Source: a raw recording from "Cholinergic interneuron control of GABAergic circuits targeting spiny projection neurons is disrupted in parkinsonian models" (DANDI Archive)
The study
Cholinergic interneurons release acetylcholine, which acts on GABAergic interneurons that regulate spiny projection neurons. The authors ask how this circuit works in healthy mice and in Parkinson's models.

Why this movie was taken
It is one of many repeated trials, from control and Parkinson's-model mice, imaging electrically evoked acetylcholine release. This is a male C57BL/6 model mouse (keyword: dopamine depletion; exact model not stated), mouse 2, slice 3, field 4, trial 1; the session ID includes "none", probably no drug. Two-photon imaging (920 nm) of GRAB-ACh3.0, a membrane sensor that brightens on binding extracellular acetylcholine, in a live 280 µm sagittal slice. Left: fluorescence. Right: dF/F against the 3 s before the pulse, -20% (black) to +150% (white). One pulse is logged at 4.95 s; the electrode is outside the field. The disc is 50 µm across; corners and central dot are unscanned. 207 frames, 0 to 10.58 s, about 19.5 per second. Three-frame temporal smoothing blurs onset, spatial smoothing hides fine detail, flicker is photon noise, and motion and bleaching are uncorrected. Structures are not labelled.

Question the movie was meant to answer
Does the acetylcholine signal change around a single electrical pulse in this field, and if so when, where and for how long?

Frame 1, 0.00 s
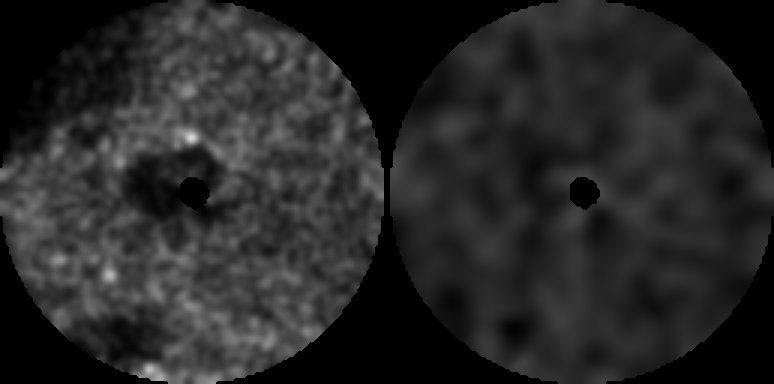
Striatal neuropil is at rest here, with acetylcholine near its pre-pulse level. Cholinergic interneurons are only about 1–2% of striatal neurons, but their axons branch so densely that even a 50 µm field should contain many release sites. In slices, these cells typically fire on their own at a few hertz. Acetylcholinesterase quickly breaks down what they release, and muscarinic autoreceptors restrain further release. The acetylcholine excites GABAergic interneurons, largely through nicotinic receptors, and these in turn regulate the spiny projection neurons.

GRAB-ACh3.0 labels the membranes of sensor-expressing cells, so the fine-grained mesh is probably packed dendrites and axons. The dim area about 12 µm wide beside the unscanned centre fits a spiny projection neuron's soma, whose interior lacks membrane sensor. The larger dim areas at the edge could be somata, vessels or axon bundles. The few bright specks cannot be identified.

The dF/F map is patchy but close to zero, with no organised hotspot; the patches are compatible with photon noise. Because dF/F is relative, it cannot reveal the absolute acetylcholine tone. The pulse at 4.95 s should depolarise cholinergic axons directly, testing how much acetylcholine this dopamine-depletion-model tissue releases and how quickly it clears.

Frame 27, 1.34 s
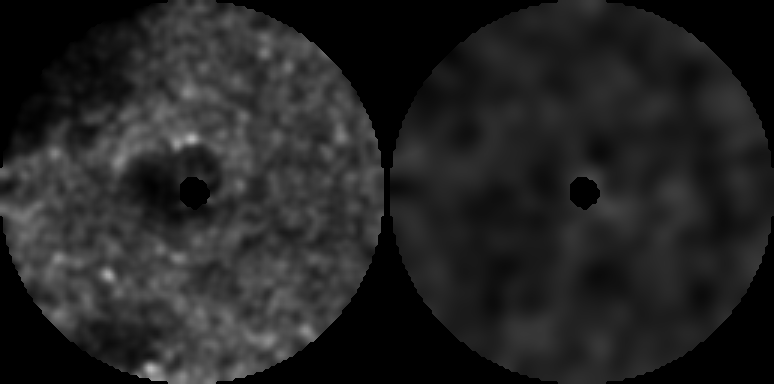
Acetylcholine release shows no spontaneous event large enough to stand out across the neuropil in this interval. The faint dF/F patches appear in different places from moment to moment and do not persist or spread, so they look like photon noise rather than release sites switching on.

The sensor is not perfectly steady, though: mean neuropil fluorescence slips from about 5% to about 1% above the later baseline (1.95 to 4.95 s). Other fields of the study, including a control, start with a similar 4–7% excess, so this smooth fall is more likely GRAB-ACh3.0 bleaching than a fall in acetylcholine tone.

This does not show that the cholinergic interneurons are silent. Tonic firing probably continues in some axons, but unsynchronised release, rapidly cleared by acetylcholinesterase and diffusion, could produce small signals that are lost in the noise of a single trial. Weak firing, or few axons left connected to their somata in the slice, would look the same.

The presumed soma and its surrounding neuropil keep their positions, so tissue movement is not hiding a sizeable change.

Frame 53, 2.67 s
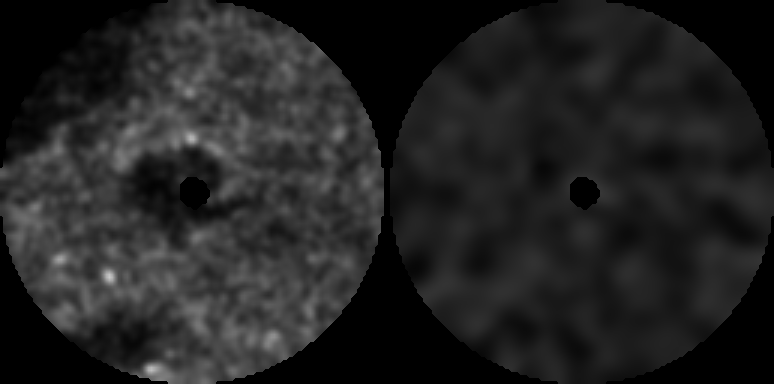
Extracellular acetylcholine stays at its resting level, with no detectable coordinated release across the neuropil or sustained local rise around the presumed soma. The weak dF/F patches still change place within a few tenths of a second, as photon noise would.

That short lifetime helps separate noise from release: in other preparations, GRAB-ACh3.0 signals fade over several hundred milliseconds or longer, so a sizeable burst from many cholinergic axons should have persisted through several of these frames. Small, scattered releases could still be missed.

The flat signal probably reflects tonic release and breakdown by acetylcholinesterase staying roughly in balance, although very low release would look the same. The neuropil also shows no obvious drift as the baseline window begins near 1.95 s, so bleaching looks minor so far. This gives a steady reference for the pulse, but does not tell us whether resting acetylcholine is altered in this Parkinson's-model tissue.

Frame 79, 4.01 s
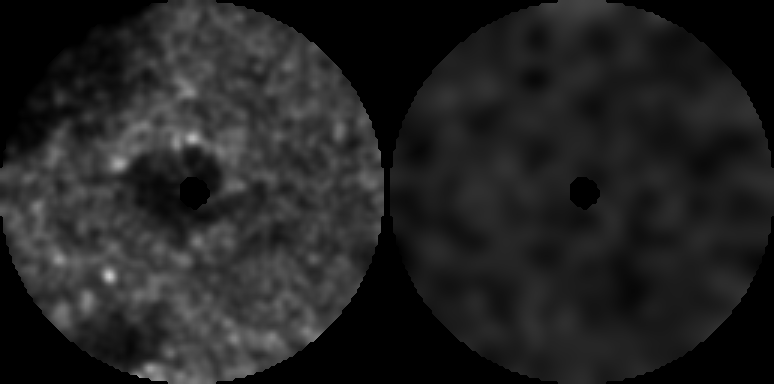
Acetylcholine has not measurably changed, and no coordinated release is visible about a second before the pulse. This interval lies inside the baseline window, so dF/F should average close to zero by construction. The stronger evidence is that the raw sensor fluorescence of the neuropil also holds steady to within about 1%, and that no dF/F patch around the presumed soma lasts from one moment to the next. A faint rise at the field edge at 4.01 s is no larger than earlier flicker.

The quiet matters for what comes next. A recent synchronous discharge could leave terminals short of vesicles or restrained by muscarinic autoreceptors, and none is seen here since recording began. Any such carry-over may be modest at this spacing: in other striatal slices, a single cholinergic interneuron driven every 5 s released acetylcholine reliably each time (PMC10611775). Undetected tonic firing could still keep terminals partly depressed, and this trial cannot show how much.

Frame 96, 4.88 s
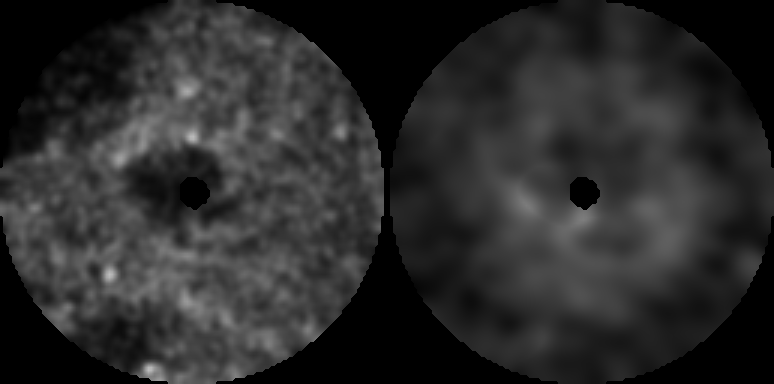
Acetylcholine release in response to the pulse is probably just becoming visible. The neuropil stays at rest through 4.83 s. By 4.88 s GRAB-ACh3.0 has brightened by roughly 15–30% across much of the inner field, more broadly and coherently than any earlier flicker. This appears before the logged pulse at 4.95 s, but the smoothing borrows from the following frame, so it is not good evidence of spontaneous release.

A single pulse would make many cholinergic axons fire almost together, and calcium entry would release vesicles within milliseconds. Near-simultaneous release from dense varicosities would explain a diffuse rise rather than a single hotspot.

The tissue also starts to move, by about 0.3 µm in this smoothed frame after holding still until now. A faint streak along one border of the presumed soma lies where such a shift would carry brighter neuropil over dimmer soma, so it need not mark stronger release.

The quiet outer rim should not yet be read as a lack of release: if the circular scan runs inward, the rim was sampled before the pulse. Whether the signal persists and fills the rim will test this.

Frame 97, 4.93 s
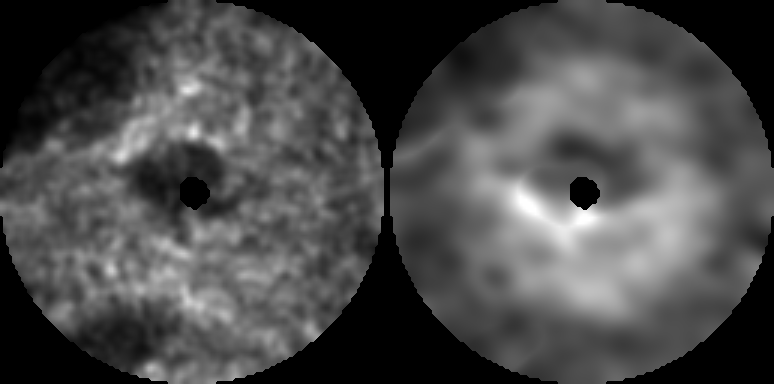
Evoked acetylcholine is now clearly rising throughout the neuropil. GRAB-ACh3.0 climbs from roughly 15–30% to about 55–95% above baseline across most of the inner field within one frame, with a matching increase in raw fluorescence. Its growth in the same places rules out photon flicker and supports near-synchronous discharge of many cholinergic varicosities. The smoothed frames cannot resolve the true rise time, which also includes sensor binding.

The apparent response is strongest, near or above 150%, along one side of the presumed soma, and weakest along the soma's opposite edge. The whole tissue has now slid about 0.8 µm, drawing brighter neuropil over the dim soma border on the first side and dim soma over neuropil on the other. That movement, rather than uneven release, explains most of this contrast. The neuropil-wide rise is the same when the shift is allowed for, so movement does not account for it.

The rim is now rising but still lags. Other fields, including a control, show the same centre-first lag, which favours an inward scan over acetylcholine spreading outward.

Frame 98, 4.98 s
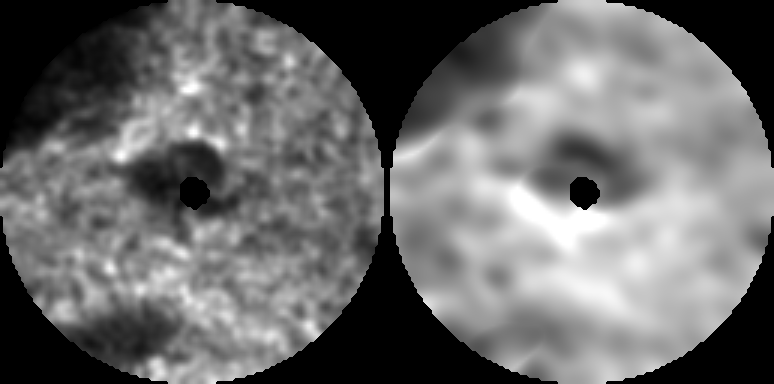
Cholinergic axons have now raised acetylcholine across nearly all the neuropil. The outer rim catches up, with GRAB-ACh3.0 going from about 25–40% to roughly 75–100% above baseline in one frame, while the inner neuropil climbs to about 85–125%. This favours local release throughout the field, with the earlier rim lag coming from scan order and smoothing. Diffusion from the centre would probably need hundreds of milliseconds to cover 20 µm or so, and transmitter would be diluted and broken down on the way.

The tissue is displaced most now, by nearly 0.9 µm, all in one direction. A uniform doubling of the signal plus that shift would itself produce a streak close to the display ceiling beside the presumed soma and a weak opposite edge. With the shift allowed for, the streak's lead shrinks to about 135% against 95% in the neuropil. The soma's interior then shows a fractional rise like that of the neuropil, but gains less than half as much fluorescence, as expected where there is little sensor membrane and much of the light may come from neuropil above and below. An abrupt mechanical push by the stimulus is one guess for the shift; in other fields responses came with only 0.1–0.3 µm of movement.

This Parkinson's-model tissue thus retains strong evoked release, but one trial cannot show whether it is altered.

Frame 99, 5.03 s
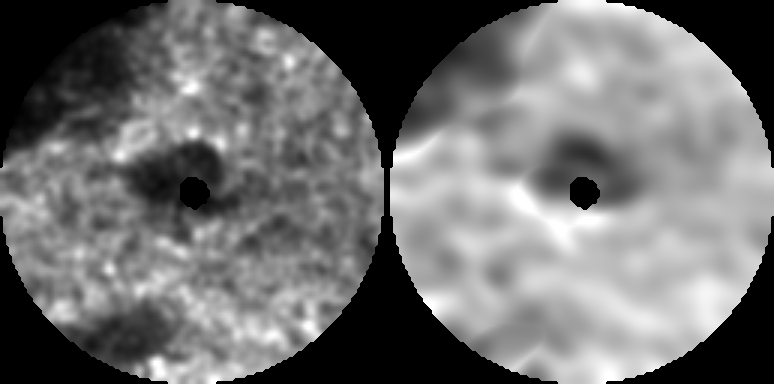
Acetylcholine release has probably given way to clearance, with the GRAB-ACh3.0 signal at or near its peak. The steep rise has stopped in the inner neuropil, where dF/F slips from about 85–125% to 75–115%. The outer neuropil still climbs, to about 90–120% in most places. An inward scan with smoothing would produce this split, because the rim's averages would shed their pre-pulse samples last, so it need not mean acetylcholine is moving outward.

One pulse should drive only a brief volley of vesicle release. Free transmitter then falls by diffusion and breakdown; modelling of striatum suggests that close to release sites diffusion does most of this over the first milliseconds, with acetylcholinesterase mattering more at longer times and distances (PMC8878708). The sensor also takes time to let go, so its brightness probably outlasts the acetylcholine itself. The inner dip is small enough to be partly noise, and only a continued fall would confirm decay.

The streak beside the soma narrows slightly but stays near the display ceiling. The tissue is still about 0.8 µm out of place, so most of that excess is still displacement.

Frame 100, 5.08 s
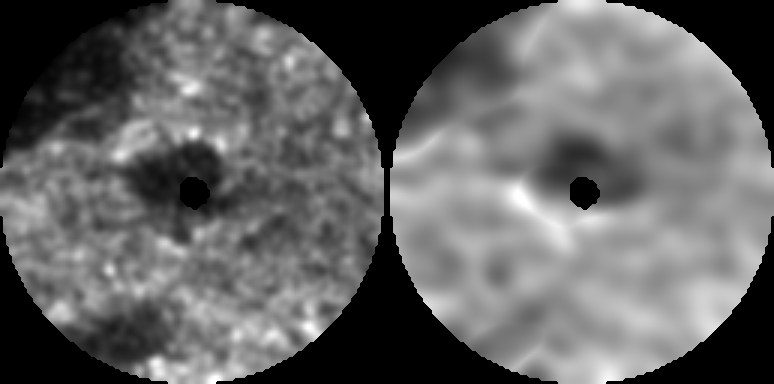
Clearance now dominates across the field, confirming that the small inner dip at 5.03 s was the start of decay. GRAB-ACh3.0 falls from about 75–115% to 65–95% above baseline in the inner neuropil, and the outer neuropil drops too, mostly to about 75–100%. The rim turning down one frame after the centre again fits scan order better than acetylcholine moving outward.

A fall throughout the neuropil suggests that release from the cholinergic axons has largely ended, with diffusion diluting the transmitter and acetylcholinesterase breaking it down. In other striatal slices, inhibiting this enzyme prolongs the GRAB-ACh3.0 response to a single pulse without a clear change in its peak (PMC13449880), so the enzyme helps set the decay. Sensor unbinding limits how fast the signal can fall, however, and some continuing release could still be hidden, so this is not a direct measure of enzyme speed.

The streak beside the presumed soma is also fading as the shared response falls and the tissue begins to creep back, from nearly 0.9 to about 0.8 µm out of place. That fits a movement-exaggerated border better than a separate, sustained source.

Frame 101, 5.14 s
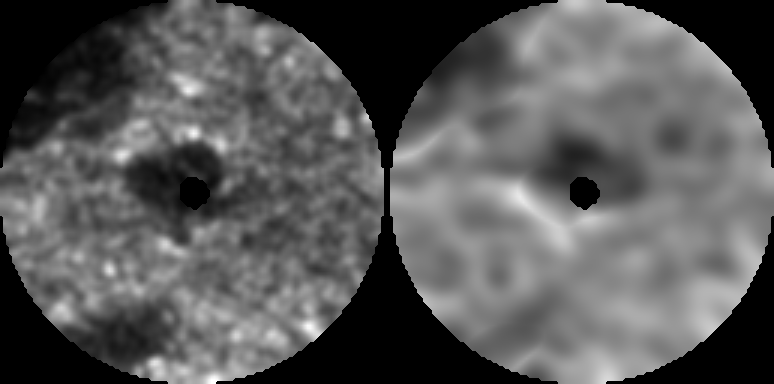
Acetylcholine clearance continues throughout the field, with no sign of a second release wave. GRAB-ACh3.0 drops by roughly another 15 percentage points in one frame, to about 50–75% above baseline in the inner neuropil and mostly 60–85% toward the rim. The inner signal has therefore lost about 40% of its peak within about 150 ms, which fits one brief volley from the cholinergic axons. Free acetylcholine has probably fallen further than this, because the sensor is slower to let it go.

The streak beside the presumed soma has now left the display ceiling, to roughly 120–135% along its brightest part. It fades alongside its surroundings and does not widen, so acetylcholine is not visibly spilling outward from it. With the continuing 0.7 µm shift allowed for, it stands only modestly above the neuropil, so most of its brightness is the displaced soma border. The low fluorescence there at rest would exaggerate what remains. Nicotinic excitation of GABAergic interneurons has probably already begun, but this sensor cannot report it.

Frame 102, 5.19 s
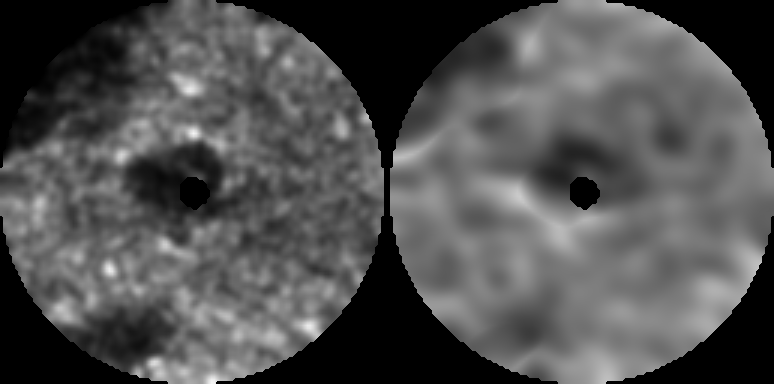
Acetylcholine clearance continues, but each step is getting smaller. GRAB-ACh3.0 drops by about 10 percentage points, to roughly 40–65% above baseline in the inner neuropil and mostly 50–75% toward the rim, after steps of about 15 points or more. A shrinking step is what roughly exponential decay predicts: as fewer sensors hold acetylcholine, fewer release it per frame. Sensor unbinding probably accounts for part of this, although lingering transmitter or weak continuing release could also slow the fall, and one frame-to-frame difference is close to the noise.

The streak beside the presumed soma falls to about 100–115% without broadening, losing its signal along with the rest of the neuropil. The soma's edge away from the streak reads only about 20%, but the tissue is still nearly 0.7 µm out of place, which darkens that edge. Its low value is therefore not a measure of how little acetylcholine reaches the cell. The neuropil is still well above rest, and later frames must show whether it returns fully.

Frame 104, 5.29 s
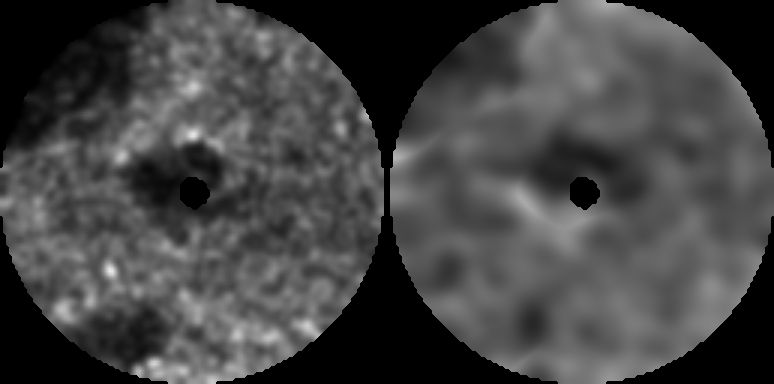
Acetylcholine clearance is still running, now more slowly. Over two frames GRAB-ACh3.0 falls by about 15 percentage points, a drop that took one frame near 5.1 s, leaving roughly 30–50% above baseline in the inner neuropil and mostly 30–60% toward the rim. About 0.3 s after the peak, some 40% of the inner signal remains, so the smaller steps now span several frames and support roughly exponential decay.

The streak beside the presumed soma drops to about 80–90%, still in step with its surroundings, so there is no sign of locally weak acetylcholinesterase or prolonged release. The comparison is limited, because the streak's height depends on a tissue shift of about 0.6 µm that is itself relaxing. A shared rate is also what sensor unbinding would impose, and could hide real differences in transmitter lifetime.

The edge of the soma away from the streak is already near baseline, partly because of the same shift. No second wave appears, so any cholinergic rebound firing is undetected so far.

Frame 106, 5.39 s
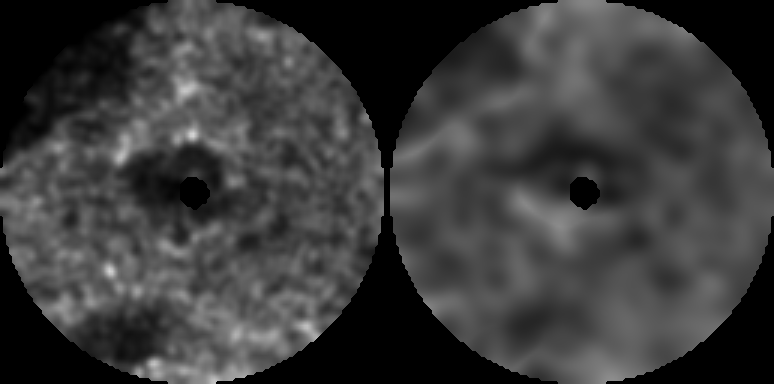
Acetylcholine clearance is now in its slow tail. Over two frames GRAB-ACh3.0 loses only about 10–15 percentage points, leaving roughly 15–35% above baseline in the inner neuropil and about 20–45% toward the rim. Synchronous release from the cholinergic axons has probably ended, so the remainder should be transmitter still being cleared and sensor still holding it. Resumed tonic firing could also contribute, but would be hard to see here.

The streak beside the presumed soma falls to about 55–65%, still in step with its surroundings. A band of neuropil bordering the large dim area reads about 45–55% and now stands out more. This sharp boundary is still displaced by about 0.6 µm, which brightens its edge; with the shift allowed for, the band is only slightly above the neuropil around it. Slower local clearance there is therefore not supported.

As the shared response shrinks, small patches differ more by noise, so they should not be read as separate release sites. The neuropil remains above rest, with no second wave.

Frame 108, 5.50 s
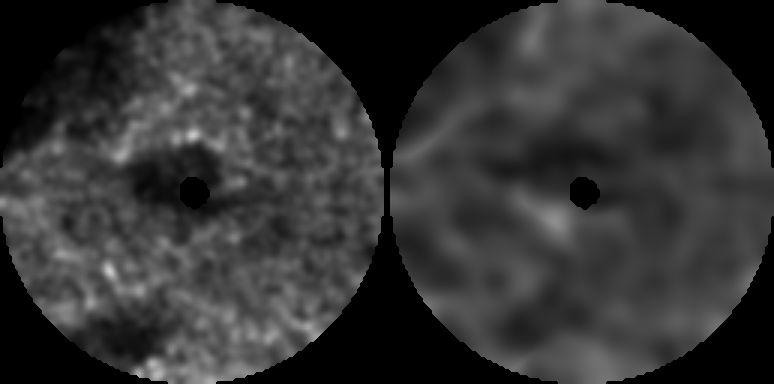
Acetylcholine clearance continues along its slow tail. GRAB-ACh3.0 loses roughly another 5–10 percentage points over two frames, to about 10–25% above baseline in the inner neuropil and mostly 15–35% toward the rim. With no rebound about half a second after the pulse, one brief cholinergic volley followed by clearance and sensor unbinding still explains most of the signal.

The band bordering the large dim area fades to about 30–45%, and with the 0.55 µm tissue shift allowed for it matches the neuropil, so slower clearance there gains no support. The same shift keeps the presumed soma's edge away from the streak near or below baseline.

The streak beside the soma is now less uniform: its outer part dims, while the end nearest the unscanned centre holds near 60–70%. The shift explains part of this, but that end still stands above its surroundings when the tissue is realigned. Lingering acetylcholine or renewed release there is possible, though low baseline fluorescence would magnify photon noise in dF/F, and two frames cannot separate these. Only a lasting excess over its surroundings would suggest locally slower clearance.

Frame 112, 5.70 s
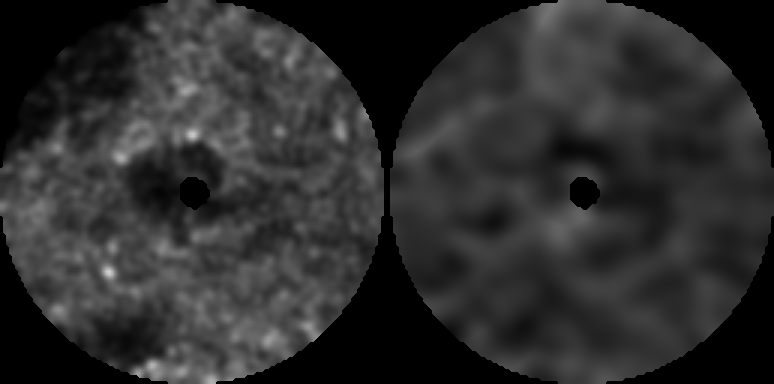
Acetylcholine clearance is nearing completion, about 0.75 s after the pulse. GRAB-ACh3.0 now sits roughly 5–20% above baseline across most of the neuropil, centre and rim alike, having lost only some 5–10 percentage points over four frames. This slow approach to rest still fits the last transmitter and bound sensor disappearing after one brief volley, although a small contribution from resumed tonic firing could be hidden in it.

The bright end of the streak beside the presumed soma did not hold its excess. It fell from about 60–70% to around 40% by 5.65 s, which argues against sustained release there. By 5.70 s the streak has lost its linear form, leaving a weak patch near the unscanned centre. The tissue remains about 0.5 µm out of place, so some excess along this border, and the dark crescent along the soma's opposite edge, would be expected from the shift alone.

No synchronous second wave follows, so any cholinergic rebound firing remains undetected.

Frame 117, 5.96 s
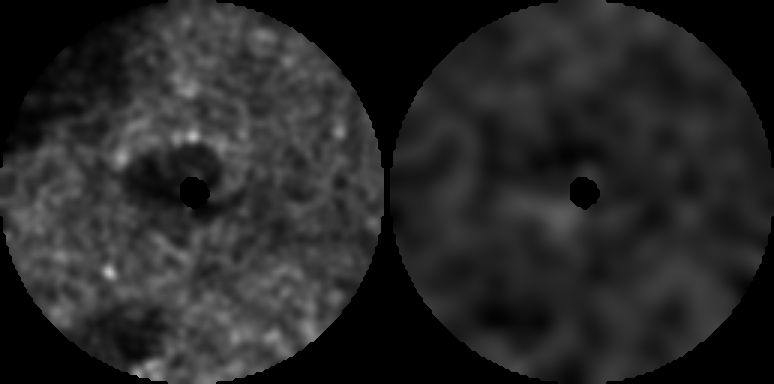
Acetylcholine is almost back to its resting level about one second after the pulse. GRAB-ACh3.0 eases from roughly 5–20% to about 0–15% above baseline across most of the neuropil, and the rim no longer clearly exceeds the centre. What remains is close to photon noise, so bound sensor, resumed tonic release and a small baseline drift cannot be told apart.

The streak beside the presumed soma fades by 5.85 s, then returns faintly in the same place, to about 25–35% at 5.96 s, while the soma's opposite edge stays slightly below baseline. A bright border facing a dark one is what the remaining 0.4 µm tissue shift would produce, and it accounts for much of this pattern, so the streak's return is not good evidence of renewed release.

The tissue is thus recovering its position more slowly than the sensor is recovering its fluorescence: about half the displacement remains when only about a twentieth of the neuropil response does.

No field-wide rise follows, so autoreceptor restraint or a pause in cholinergic firing remains possible but untested here.

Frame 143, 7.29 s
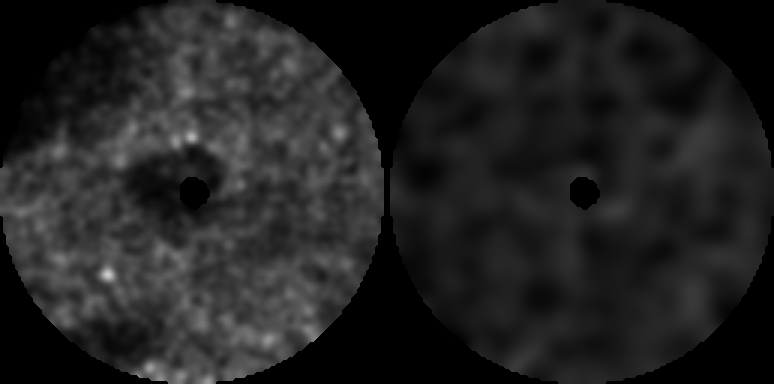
Acetylcholine has returned to rest across the field by about 6.6 to 6.8 s, under two seconds after the pulse. The mean neuropil signal meets its pre-pulse level then and stays within about 1–2% of it through 7.29 s, with no field-wide rebound. Slow sensor bleaching could still mask a last few per cent of the tail.

Before that, one small site behaved differently. Neuropil beside the presumed soma, overlapping the streak, brightened from about 25–35% to roughly 60% at 6.16 s, with a matching rise in raw fluorescence, over a smoothed area about 7 µm wide. It faded to around 25–30% by 6.42 s and was gone by 6.83 s. The lingering tissue shift inflates this but does not explain it: the shift of about 0.4 µm was relaxing smoothly, with no jump at that moment, and would add only some 15–20%. With it allowed for, the site still rises from about 15% to nearly 50% within two frames, some 40 points above its neighbours, against about 10 at most before the pulse.

A rise this fast with a decay of about 0.3 s suits a brief release, perhaps discharge from a few varicosities. Movement in depth, which a single plane cannot exclude, and low baseline fluorescence are alternatives, and a single occurrence cannot settle this.

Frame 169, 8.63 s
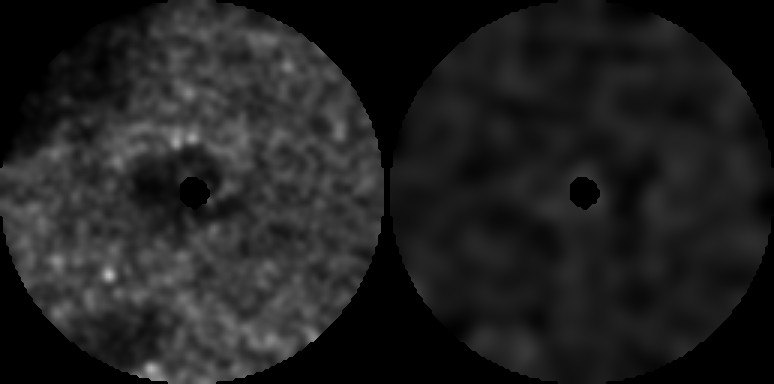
Acetylcholine shows no late field-wide release from 7.29 to 8.63 s, about 2.3 to 3.7 s after the pulse. The weak dF/F patches change place between moments in both centre and rim, as photon noise would.

The sensor itself does not hold quite level: mean neuropil fluorescence slips from about 1% to 3–4% below its pre-pulse value. The fall is smooth and continues the slow decline seen before the pulse, and other fields of the study, including a control, also sink a few per cent. Gradual bleaching is therefore the likelier cause. A modest drop in tonic acetylcholine from a pause in cholinergic firing could hide within it, but a large, sustained dip is not present. A brief pause could also have been buried under the decaying response, or resting acetylcholine may be too low for its loss to show.

The tissue has crept back to within about 0.1 µm of its original position by the end of this interval, and the border contrast around the presumed soma has gone with it. The site that brightened near 6.16 s has not visibly repeated, which argues against a regularly active hotspot there.

